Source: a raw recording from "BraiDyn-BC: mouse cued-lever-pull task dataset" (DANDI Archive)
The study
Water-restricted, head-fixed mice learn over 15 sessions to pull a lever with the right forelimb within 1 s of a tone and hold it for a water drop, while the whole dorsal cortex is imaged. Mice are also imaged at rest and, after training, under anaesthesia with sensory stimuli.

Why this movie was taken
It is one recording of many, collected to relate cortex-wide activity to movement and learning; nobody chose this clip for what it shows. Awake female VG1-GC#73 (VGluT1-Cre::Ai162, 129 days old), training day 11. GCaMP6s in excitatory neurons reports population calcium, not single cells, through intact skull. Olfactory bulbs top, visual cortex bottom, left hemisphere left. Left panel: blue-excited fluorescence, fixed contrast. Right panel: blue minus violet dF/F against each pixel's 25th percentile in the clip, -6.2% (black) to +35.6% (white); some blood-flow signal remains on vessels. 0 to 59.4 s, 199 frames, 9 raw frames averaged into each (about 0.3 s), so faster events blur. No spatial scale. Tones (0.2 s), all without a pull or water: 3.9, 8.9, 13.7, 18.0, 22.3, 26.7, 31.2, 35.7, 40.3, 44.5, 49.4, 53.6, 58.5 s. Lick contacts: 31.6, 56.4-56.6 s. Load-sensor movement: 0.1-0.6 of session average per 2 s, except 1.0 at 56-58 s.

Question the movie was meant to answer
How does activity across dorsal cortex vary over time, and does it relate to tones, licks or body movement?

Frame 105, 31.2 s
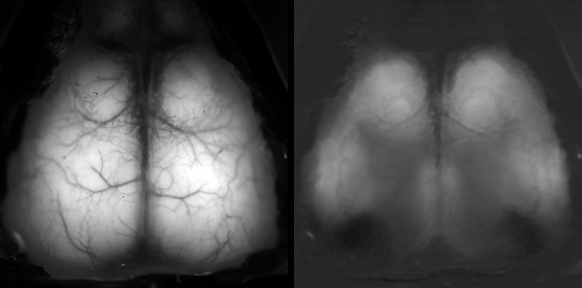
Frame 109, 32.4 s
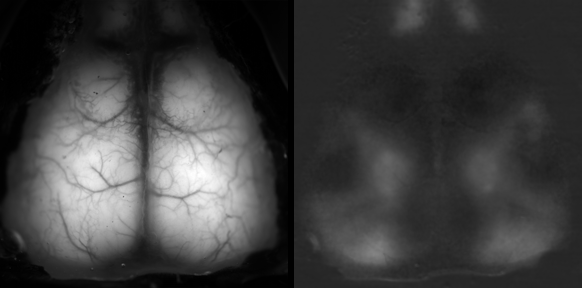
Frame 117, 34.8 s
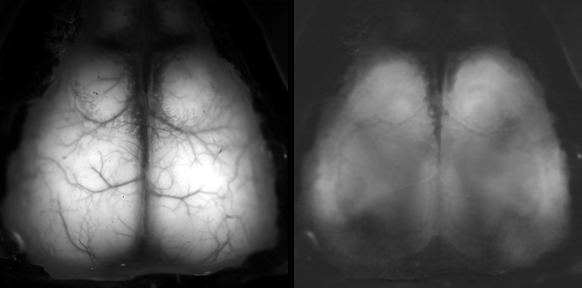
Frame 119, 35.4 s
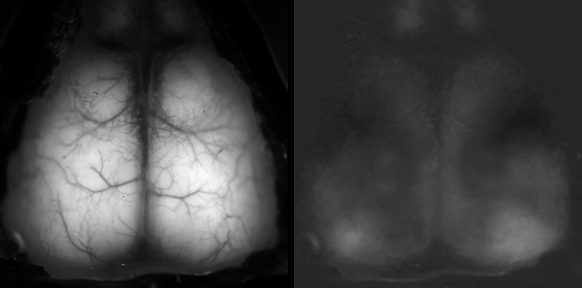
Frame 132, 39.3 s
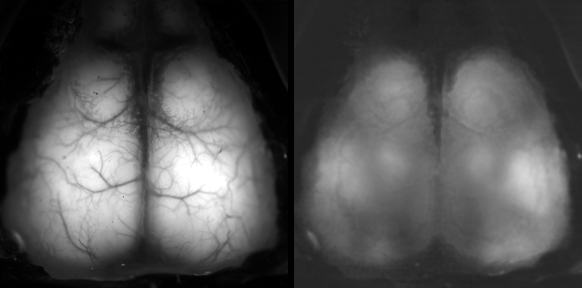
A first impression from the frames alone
The movement-linked pattern is close to a photographic negative of the whisker-like pattern. At 28.8 s paired medial frontal and lateral barrel-like patches are active while surrounding cortex is low. At 57.3-57.6 s, during the largest recorded movement, the same two pairs of territories are low, and the left barrel-like core is ringed by active body cortex. Whisker sensory and motor cortices are known to be reciprocally connected. This pair may therefore be switched off as a unit when limb and trunk cortex engages, by lateral inhibition or because whisking stops. Delayed blood-flow absorption in the core is an alternative. The negative pattern is clear in only one event.

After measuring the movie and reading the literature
Whisker-like cortex lags limb cortex during movement
In all five awake clips (four mice) a frontal patch and a side patch that probably serve the whiskers became less active relative to limb cortex as the mouse moved more, but both fell below their own quiet level in only one clip, so they are usually left behind and not switched off.

First, what went against the idea. If the frontal and lateral patches were switched off during movement, both should fall. In the five awake clips (four mice), comparing high-load with low-load bins, both fell in one, the main clip; in other6, the same mouse a day of training earlier, both rose. The missing control, comparing the patches with cortex that excludes limb areas, gave a split result. The frontal patch is low with load in 4 of 5 clips, the lateral patch in 3 of 5, one weakly; other3 shows neither. Whisking, the natural behavioural explanation, could not be tested.

What is seen is sound. Around 57 s, paired frontal patches and lateral cores are dark against bright limb and trunk cortex, in the places that were bright at 28.8 s. Frames 193-194 correlate with frame 97 at about -0.7. Such negatives are common once the mean is removed (8.5% of pairs below -0.5), and the strongest follows a lick at 31.6 s. Dropping both events leaves the load relation at about -0.5. At 57 s the core rises, then returns to its already low earlier level.

In 5 of 5 awake clips, load correlates negatively with patch minus limb. In 6 of 6 clips, anaesthesia included, the two patches co-vary after global regression (r 0.47-0.82), so they look like a standing pair. The lateral core overlaps part of the field evoked by whisker stimulation in this mouse; that the frontal partner is whisker motor cortex is inferred.

Could processing have made it? Each frame averages nine raw frames, so sequences under 0.3 s are blurred, and the 25th-percentile baseline means 'low' is relative to this clip. Blue minus violet deepens the contrast (-8.5 against -5.6% in blue), but blue alone keeps it, and estimated violet moves opposite to a vascular dip in the core. The excerpt is short and has one sizeable movement. Processing therefore affects depth, probably not the pattern.

The best reading is that movement recruits limb cortex far more than the whisker-like pair, with true dips in some events. Cause is untested: neither inhibition nor whisking was measured. The nearest opened paper, PMC5883328, already reports limb depolarisation and barrel hyperpolarisation in running mice; barrel-motor pairing is also published (PMC5328594). What remains is the movement-linked lag of the frontal patch, shown in these clips only. The source paper, in the passages read, does not report it.

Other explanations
Active suppression of the pair by limb cortex: for, absolute falls in main and in the frontal patch of other2, frontal below the rest in 4 of 5, the pair falling at 4 of 19 limb rises in other6, and published S1b hyperpolarisation (PMC5883328). Against, absolute rises of both in other6 and other3, derivative correlation positive at zero lag (0.61, 0.47). Population fluorescence cannot show inhibition. About 20% as a contributor to some dips.
Whisking stops: not testable, no whisker trace or video here. About 20%.
Depression after a preceding burst: for, the pair is very active at 31.2 s and low 1.2 s later; 1-2 s depression is published (PMC5328594). Against, at 57 s the pair was already low at 55.8 s with no strong burst just before. About 20% for the 32-33 s event, lower for 57 s.
Blood flow alone: a delayed absorption dip would lower violet in the core; it rises, and blue alone keeps the pattern. Under 10%; but the subtraction deepens the contrast, and violet was inferred from 8-bit panels.
Mean removal or limb-only change: contributes; it explains most of the lateral result in other5 and other3, not the frontal result in 4 of 5.

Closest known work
Nearest: PMC5883328 (opened; keyword passages). Wide-field voltage imaging; running depolarises limb sensorimotor cortex and hyperpolarises barrel cortex. Same: limb and barrel part company with movement. Differs: voltage, treadmill, left hemisphere, absolute hyperpolarisation; no frontal partner in passages read. Left as new: the frontal patch, and lever-task calcium data from both hemispheres; modest.
PMC5328594 (opened; keyword passages): barrel neurons link to a bilateral barrel-motor calcium map, with 1-2 s depression after activation in some. Same: the pairing. Differs: spike-triggered, no movement contrast.
PMC10120783 (opened; passages): locomotion raises activity widely; barrel-like nodes gain connectivity at onset. No negative core in passages read.
PMC10731520 (opened; passages): global signal correlates with duration of whisking or forelimb movement. No negative core in passages read.
PMC6608481 (tried, not in the open collection): title only.

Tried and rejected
Negative seen in one event only: rejected.
A rare match: rejected.
Blood dip alone: rejected.
Pair always low against non-limb cortex: rejected, lateral fails in other5 and other3, frontal in other3.
Core outside whisker cortex: late-window map suggested it, frame-by-frame maps show partial overlap; two stimuli only.
Limb activity leading the pair's fall: no such lag at 0.3 s.
PCA: pair against limb is PC2 of main (17%, rho load -0.52); other6 PC1 is limb against the rest (51%, rho 0.83).
Limits: load is 2 s means; patches in other mice placed by offset from limb spots chosen by eye on activity maps, not an atlas; searches used up.

